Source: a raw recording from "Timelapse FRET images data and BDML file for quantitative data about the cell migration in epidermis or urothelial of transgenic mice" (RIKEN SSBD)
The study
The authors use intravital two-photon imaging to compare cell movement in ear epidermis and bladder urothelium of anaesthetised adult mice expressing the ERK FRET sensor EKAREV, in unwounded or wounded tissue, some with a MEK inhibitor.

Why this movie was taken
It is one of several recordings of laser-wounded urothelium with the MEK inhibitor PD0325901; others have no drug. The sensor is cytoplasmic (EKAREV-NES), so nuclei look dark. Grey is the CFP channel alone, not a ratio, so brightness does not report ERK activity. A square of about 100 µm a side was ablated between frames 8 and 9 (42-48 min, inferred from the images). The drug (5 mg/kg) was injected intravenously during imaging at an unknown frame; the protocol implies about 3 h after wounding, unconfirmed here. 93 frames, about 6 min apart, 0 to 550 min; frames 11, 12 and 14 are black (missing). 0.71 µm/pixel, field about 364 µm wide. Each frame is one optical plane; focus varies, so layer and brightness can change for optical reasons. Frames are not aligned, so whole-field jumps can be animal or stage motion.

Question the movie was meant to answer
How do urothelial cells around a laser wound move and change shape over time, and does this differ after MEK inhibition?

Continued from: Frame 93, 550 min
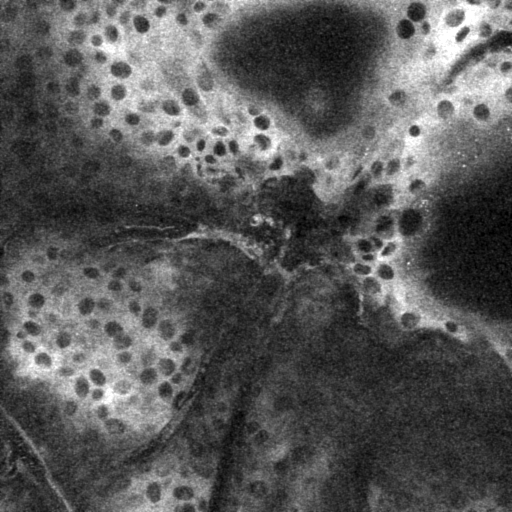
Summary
The urothelium is a thin layered barrier of large umbrella cells over smaller intermediate and basal cells, resting on vascular stroma. It is normally nearly still, and nuclei kept their places from 0 to 42 min. By 48 min, ablation had removed the sensor-filled cells, leaving a dark zone about 170 µm across.

The sheet then moved inward over a stable bed, whose landmarks kept their spacing to a few micrometres. The left-right gap narrowed to about 155 µm at 120 min and 140 µm at 179 min. Closure continued on all sides until about 508 min, with local pauses: the upper arc gained about 8 µm at 179-215 min, then held until about 257 min, while other margins kept moving. No closure was measurable at 514-550 min, and an opening roughly 60 µm across remained in that plane.

Traceable marginal cells kept their neighbours, with no clear division, and cells behind the edge followed, so sheet movement is the likeliest mechanism. Crawling and edge tension could not be separated.

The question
Partly answered. Cells advance together, a few micrometres an hour. Nuclei within about 100 µm of the wound moved in at roughly 3 µm/h at 179-227 min, about 2 µm/h from 257 to 508 min, and under 1 µm/h at the end. Upper and lower margins still converged at about 10 µm/h at 311-383 min. Near the wound, elongated nuclei went from no orientation to a modest tendency to point at it (clearest about 210-390 min).

There is no abrupt change near the presumed injection (about 228 min). The gradual slowing could be the drug, a shrinking wound, obstruction or changing planes. In one undrugged recording of this series, nearby nuclei moved somewhat faster at 200-500 min (about 3-5 µm/h), yet the gap barely shrank for five hours and was still open after fifteen. One differently shaped wound cannot settle the comparison. Other work found no ERK wave at urothelial wounds and describes gliding over the tissue beneath (PMC7383902). Injection time and ERK activity remain unknown here.

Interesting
1. The probable umbrella-cell nucleus above the wound travelled about 15 µm toward it from 179 to 502 min, about 3 µm/h, similar to smaller nuclei near the wound. Superficial and deeper cells may glide together. Confidence is moderate for the movement, low for the shared mechanism. Uroplakin or keratin-20 labelling with volumetric imaging would test it.

2. Nuclei near the wound become narrower: about a fifth to a third were clearly elongated early, over 40% late (466-550 min). The number in the upper-left patch stayed near 20, so stretching fits better than crowding. Confidence is low, because newly focused layers look similar. Membrane-labelled volumes and tension-release cuts would help.

3. A small ring- or C-shaped body beside the probable vessel kept its place from 72 min to the end, so it is more likely debris or a resident stromal cell than a migrating leukocyte. Confidence is moderate. A leukocyte reporter and a vascular dye would decide.

